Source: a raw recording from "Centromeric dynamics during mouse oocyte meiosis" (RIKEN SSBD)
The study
The collection holds confocal time-lapses of mouse oocytes in meiosis, about SUMO, PIAS ligases, Sgo2 and PP2A at centromeres and about centromeric cohesion.

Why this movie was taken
It is one of several recordings of oocytes with dominant-negative PIAS tethered to kinetochores. Here the fusion is mNeonGreen-PIAS(dn)-Rec8f(nc)-CENP-C, whose Rec8 fragment is, by its name, non-cleavable ("mut" in the file name probably means this); sister recordings carry the cleavable version. Left panel: fluorescence, green is mNeonGreen on the fusion, magenta is H2B-mCherry (chromosomes), a maximum projection of 10 planes 2.6 µm apart, so depth is lost and anything outside the stack is not seen. Right panel: transmitted light, middle plane only. 0.119 µm per pixel, field 30 µm, only part of the oocyte. 161 frames, about 5.86 min apart, 0 to 937.1 min; time zero is the first frame, and its meiotic stage is not recorded. 14 frames are missing and black. Jumps of the whole field are probably microscope re-centring. Images are smoothed, gamma 0.8, with one fixed contrast per channel for this movie, so a weak channel can show mostly background; bleaching is uncorrected. The recording was not chosen for what it shows and may be uneventful.

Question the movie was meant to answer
With dominant-negative PIAS tethered through a non-cleavable Rec8 fragment, where is the fusion seen over time, and how do the chromosomes behave? (Inferred from the record.)

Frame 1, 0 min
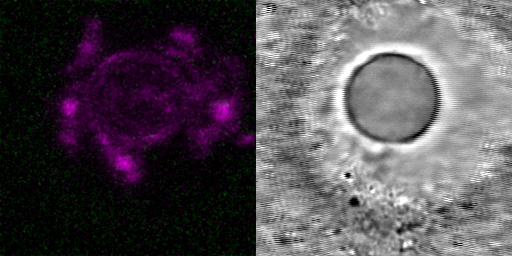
The oocyte is still in prophase I arrest: its nucleus, the germinal vesicle, is intact. Transmitted light shows a smooth, roughly 11 µm nucleolus in clear nucleoplasm, with granular cytoplasm beyond. H2B-mCherry marks decondensed chromatin as a thin, incomplete shell around the nucleolus and as diffuse clumps further out in the nucleus. The few brightest spots are probably chromocentres, where pericentromeric heterochromatin clusters; individual bivalents cannot be resolved.

In mouse oocytes, resumption of meiosis through CDK1 activation normally breaks down the nuclear envelope, disperses the nucleolus and condenses 20 bivalents, which a spindle then aligns. At anaphase I, separase cleaves Rec8 cohesin along the arms, while Sgo2–PP2A protects it at centromeres so that sister chromatids stay paired until meiosis II.

The experiment uses CENP-C to bring dominant-negative PIAS to kinetochores, presumably to disturb SUMO ligation there. The Rec8 fragment acts as a linker: separase should release PIAS(dn) from a cleavable version, but a non-cleavable one should keep it tethered through anaphase.

The mNeonGreen fusion shows no centromeric foci yet, only speckle at background level. Probably little protein has accumulated, although a weak signal could be hidden at this contrast.

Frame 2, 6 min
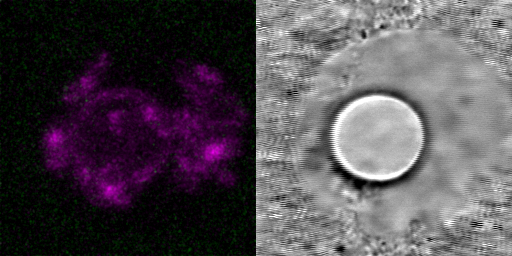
The oocyte stays in prophase I arrest, with no sign yet of nuclear envelope breakdown. The germinal vesicle now shows a smooth boundary along its upper side, separating clear nucleoplasm, about 24 µm across, from granular cytoplasm. The nucleolus sits off-centre and is still round and about 11 µm wide, so its disassembly has not begun. Its rim flips from dark to bright because the focal plane has shifted, not because its composition changed.

H2B-mCherry chromatin keeps the same arrangement: a partial shell around the nucleolus, with clumps further out. Two patches now overlie the nucleolus in projection; they are probably chromatin on its upper or lower surface brought into the stack by refocusing, rather than new condensation. In other mouse oocytes, chromatin enclosing the nucleolus accompanies transcriptional silencing and competence to resume meiosis; the incomplete shell here leaves that state uncertain.

The fusion still forms no detectable centromeric foci.

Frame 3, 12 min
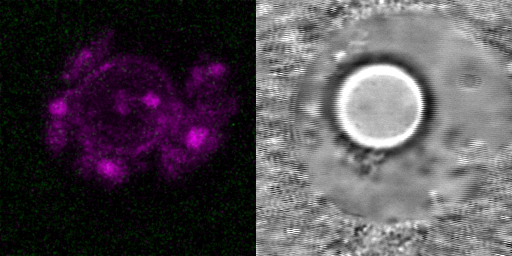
The oocyte is still in prophase I arrest. The germinal vesicle keeps a smooth border, now visible at top and bottom about 24 µm apart, and the nucleolus remains round and sharp-edged, so neither envelope breakdown nor nucleolar disassembly has begun.

The nucleus is not rigid inside, however. The nucleolus moved about 3.7 µm, further than the nuclear border, and the chromatin along its left and lower sides moved with it, as expected if attached. The clumps to its right moved less and in different directions, so they seem to be held separately. The two patches over the nucleolus shifted together relative to its outline, suggesting that it also rolled. In other mouse oocytes, cytoplasmic actin and microtubules jostle the nucleus; that may be the cause here.

The H2B-mCherry spots look slightly tighter and brighter. This could be early condensation, but refocusing may explain it. Grainy material beneath the nucleolus coincides with one chromatin clump, so it is probably chromatin rather than nucleolar breakdown.

The fusion still shows no centromeric foci.

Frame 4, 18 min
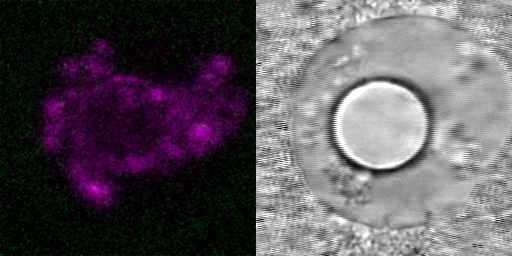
The oocyte remains in prophase I arrest with its germinal vesicle intact: the nuclear border is now traceable around most of its outline, about 25 µm across. A shallow notch along its lower edge could be a fold in the envelope, but one frame cannot show whether it is an early sign of breakdown. The nucleolus is still round and sharp-edged.

The nucleolus moved again, about 2.3 µm downward, while the nuclear border barely shifted. The lower-left chromatin clump and its grainy counterpart in transmitted light moved down together, supporting that this material is chromatin. Chromatin at the far left and right hardly moved, so part of it is probably held elsewhere, perhaps at the envelope. The brighter patch over the nucleolus now lies near its upper-right edge, consistent with further rolling.

The H2B-mCherry spots are dimmer and broader again, so the tightening at 12 min was probably focus, not condensation. The fusion still forms no centromeric foci.

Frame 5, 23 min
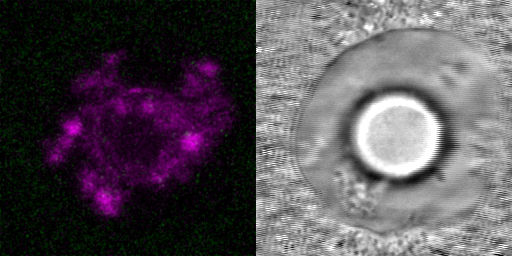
The oocyte is still in prophase I arrest, and its nuclear contents keep turning and shifting. The nucleolus moved about 2 µm toward the lower right, further than the envelope did. The grainy lower-left chromatin clump moved with it, while the upper-right and right clumps moved the opposite way, toward the nucleus centre. The H2B-mCherry pattern is therefore narrower across but about as tall as before. Such one-directional narrowing fits a nucleus or nucleolus rotating under the projection better than overall chromatin contraction. The two patches over the nucleolus slipped about 3 µm leftward relative to its outline, again as expected of rolling.

The left and right chromatin spots are brighter and more compact, but a similar tightening at 12 min reversed, so condensation remains unproven. The nucleolus stays round; its thicker rim and slightly smaller outline suggest defocus, not disassembly. The lower-edge notch at 18 min is no longer distinct, which argues against early envelope breakdown. The fusion still forms no centromeric foci.

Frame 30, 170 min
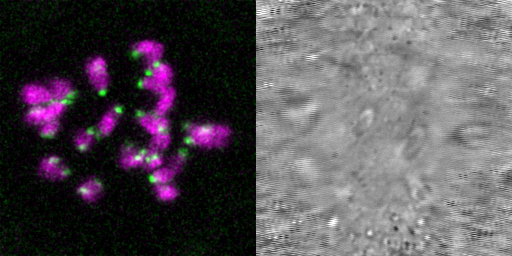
The oocyte has resumed meiosis and is now probably in prometaphase I. The envelope and nucleolus broke down between 35 and 47 min: at 35 min both were intact, and at 47 min the nucleolus had dispersed, leaving only a small remnant, while H2B-mCherry chromatin had condensed into threads. CDK1 activation would normally drive this. By 76 min the threads had shortened into compact, separate bodies, most likely bivalents.

The fusion formed its first foci at 47 min and bright ones by 53 min, at first in clusters, then mostly at chromosome ends, where mouse telocentric centromeres lie, and not along the arms. CENP-C targeting therefore works. Foci appear as the envelope opens, so centromeres may gain access to cytoplasmic fusion protein then, although protein build-up may contribute. Several smaller bodies carry a focus near each end, as expected of bivalents with two homologous centromeres.

The chromosomes still span about 25 by 19 µm, close to the former nucleus, so they have not congressed. Foci of the outermost chromosomes mainly face inward, with arms outward, probably because forming spindle microtubules draw in the kinetochores. No PIAS(dn) effect can be judged yet.

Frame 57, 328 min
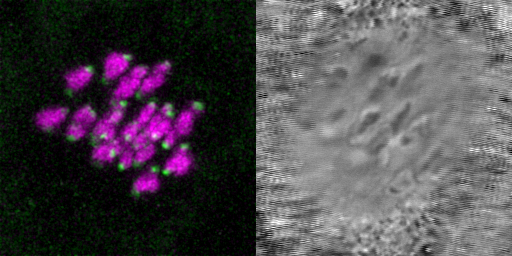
The oocyte has built a working bipolar spindle and most bivalents now look bioriented, which puts it in late prometaphase I. The scattered chromosomes of 170 min have become largely parallel, and many carry fusion foci at opposite ends along one shared axis. This is expected when homologous kinetochores are pulled toward opposite poles while arm cohesion and crossovers hold the homologues together. The spindle is unlabelled, but a clear, granule-poor zone with streaks along the same axis in transmitted light supports it.

Congression is incomplete. Bivalents still sit staggered along the axis, over about 16 µm, and outer ones stand apart from the central cluster. Their neighbour relations keep changing, so they are probably still shifting along microtubules. Whether PIAS(dn) delays alignment cannot be judged without a control.

The fusion stays at centromeric ends, so tethering persists, although foci look dimmer, perhaps through bleaching, depth or protein loss. No homologues have separated, so Rec8 cleavage is not yet tested.

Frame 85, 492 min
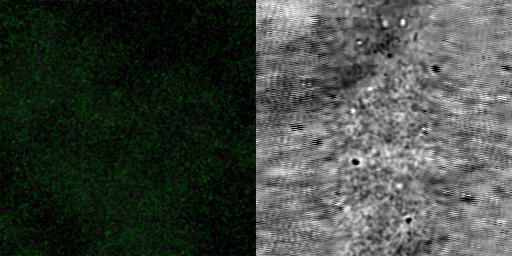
The oocyte completes congression and then enters anaphase I, its homologues separating at about 451 min. The bivalents drew together after 328 min, their shared axis turned gradually through roughly a right angle between about 404 and 439 min as the spindle or oocyte rotated, and by 433–445 min they formed one plate with fusion foci on its two opposite faces. At 451 min two chromosome sets lay more than 11 µm apart, and at 457 min about 24 µm or more, one set being partly cut off. Bivalents can normally come apart like this only after separase cleaves arm Rec8, so separase was probably active by then. Dark boundaries between the sets at 457 min are probably the cleavage furrow, although a complete polar body is not in view.

PIAS(dn) fusion foci stayed on the separated chromosomes, mostly at their poleward ends in the fully visible set. At 463–469 min they were about as bright above background as just before separation, so the tether outlasted anaphase onset, as expected of a non-cleavable linker.

One set, probably the oocyte's own, tightened into a partly ring-like group at 469–474 min and left the imaged region by 492 min, moving about 7 and then 4 µm between frames; field displacement probably contributes.

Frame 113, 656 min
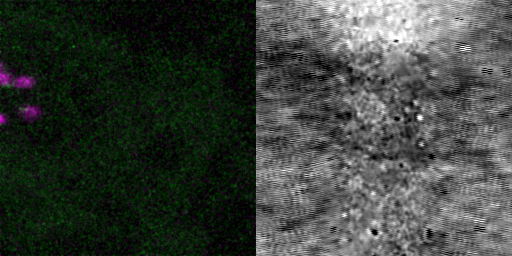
After anaphase I, one chromosome set comes back into view and breaks up into separate bodies, probably as the oocyte enters meiosis II. H2B-mCherry returned at the edge of the field at 521 min, as a compact fan at 539–545 min; between about 551 and 609 min single bodies, mostly 2–3.5 µm long, spread up to about 15 µm into the field. The chromosomes stay condensed, as is normal between the two meiotic divisions. They do not move as one block and are probably handled individually by a reforming spindle; a granule-poor zone beside them at about 570–600 min fits this. Only a few bodies remain in view at the edge from 633 to 656 min.

They could be dyads not yet aligned, or single chromatids if centromeric cohesion failed; their size does not decide this, and a set belonging to the polar body is not fully excluded. Scattering after anaphase also occurs in a sister oocyte with the cleavable tether, so it cannot be assigned to the non-cleavable one.

The fusion is still clear on some chromosomes at 539–551 min and exceeds background on roughly half of the bodies later, sometimes at one end. Some PIAS(dn) therefore probably persists after anaphase I; its dimness could reflect bleaching, depth or protein loss.

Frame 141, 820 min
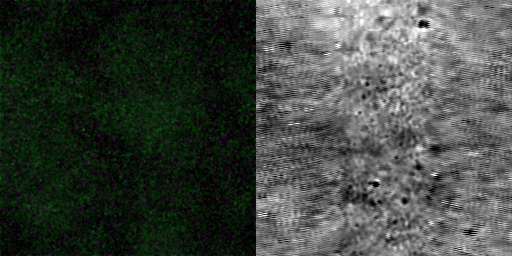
The separate chromosomes stay in view for nearly two more hours and then leave the imaged volume, so how meiosis II proceeds cannot be read. H2B-mCherry bodies about 2–3 µm long kept changing position relative to one another: at 691 min several lay in a loose row reaching about 12 µm into the field, two remained at 750 min and one at its edge at 773 min. None appears from 779 to 820 min. Having been close to the edge, they most likely moved out with the spindle, or the oocyte drifted or turned; nothing here suggests chromatin loss. Their scattered positions show no compact plate in view, but most of the set may lie outside the field.

A smooth, granule-poor zone bordered the bodies at about 720–726 min and may be part of a spindle. Later only granular cytoplasm remains, with no recognisable furrow or polar body.

The fusion exceeds background on most visible bodies at 656–679 min but on few after about 710 min, when the bodies are also few and near the edge. This could be bleaching, depth or real loss, so it does not show release of PIAS(dn). Once no centromeres are in view, only a faint haze remains, perhaps unbound protein or autofluorescence.

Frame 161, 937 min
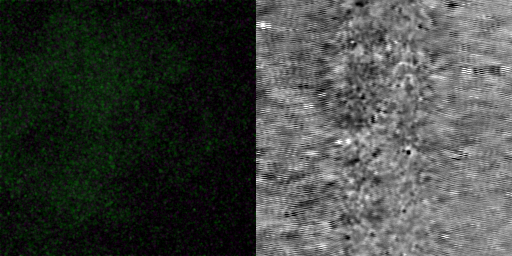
The oocyte's chromosomes do not return before the recording ends, so its final meiotic stage is unseen; having passed anaphase I, it is presumably in meiosis II. No H2B-mCherry bodies are visible from 820 to 937 min, and no furrow, polar body or spindle zone can be recognised. The granular cytoplasm rearranges within 6 min, too fast to follow individual granules, so streaming cannot be told from drift or focus changes.

The fusion's faint haze, almost even across the field at 820 min, became uneven from about 840 min and is about twice as strong on one side by 920–937 min. Soluble protein or autofluorescence in thicker cytoplasm there could explain this. Tiny specks at 925 min lack H2B-mCherry and do not persist, so they are not evidence of centromeres.

Overall, the movie shows PIAS(dn) reaching centromeres as the nucleus breaks down, bivalents biorienting, homologues separating, and fusion foci staying on the separated chromosomes. It does not show whether PIAS(dn) makes sister chromatids separate early or alters meiosis II.

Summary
A mouse oocyte leaves prophase arrest by dismantling its nucleus, condensing 20 bivalents and building a spindle that pulls homologous kinetochores toward opposite poles while cohesin and crossovers hold the homologues together; separase then cleaves arm cohesin and the homologues part. This oocyte stayed arrested to 35 min, with an intact germinal vesicle, a round nucleolus and diffuse chromatin. Its envelope and nucleolus broke down between 35 and 47 min; chromatin had condensed into threads and the first PIAS(dn) fusion foci were present by 47 min. By 170 min compact bivalents carried fusion at their centromeric ends, by 328 min many were bioriented along one axis, and by 433–445 min they formed a plate. Anaphase I followed at about 451 min, roughly 6.7 h after envelope breakdown: two sets lay more than 11 µm apart, then about 24 µm or more at 457 min, with a probable cleavage furrow between them. One set tightened and left the field by 492 min. It probably returned from 521 min and broke up into separate bodies, which stayed in view until 773 min. None was visible from 779 to 937 min, so meiosis II was not followed to an end.

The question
The movie largely answers it. The fusion is undetectable in the germinal vesicle, concentrates at centromeric ends as the envelope breaks down, not along arms, and stays on chromosomes through homologue separation: foci lie mostly poleward at 451 min and at 463–469 min are about as bright above background as just before. The non-cleavable tether therefore outlasts anaphase I onset, and weaker signal persists on many bodies to about 680 min. Foci alone do not prove that non-cleavability is the reason, because two cleavable sister oocytes dimmed at anaphase but also showed foci soon after it; those became sparse later, while two other non-cleavable oocytes kept foci to the end. Bivalents condense, biorient, congress and separate, so tethered PIAS(dn) does not block meiosis I here. Whether the later bodies are dyads or prematurely separated chromatids is unresolved, and there is no control without PIAS(dn).

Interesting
1. Fusion foci appear with nuclear breakdown. In this oocyte and four sisters, whose breakdown came at different times after recording began, foci appeared within one or two frames of losing the nucleolus. This favours loading when the envelope opens over a fixed protein build-up time. The timing is secure; the cause is a guess. Holding oocytes in prophase with a CDK1 or PDE3 inhibitor would show whether foci form anyway.

2. After anaphase I, separate chromosomes spread over about 15 µm rather than forming a visible plate. They may be dyads awaiting a meiosis II spindle, or chromatids that lost centromeric cohesion. The scatter is fairly certain, its cause is not, and a cleavable sister oocyte also shows it. Three-dimensional imaging of the whole set, with paired centromeres counted in spreads and a kinetochore-tethered control lacking PIAS(dn), would test it.

3. At 170 min, outermost chromosomes mostly pointed their foci inward and arms outward. Early microtubules may pull kinetochores in while pushing arms away. The pattern is moderately certain (10 of 13 outer foci), though projection may distort it. Labelled tubulin, nocodazole and three-dimensional kinetochore tracking would test it.

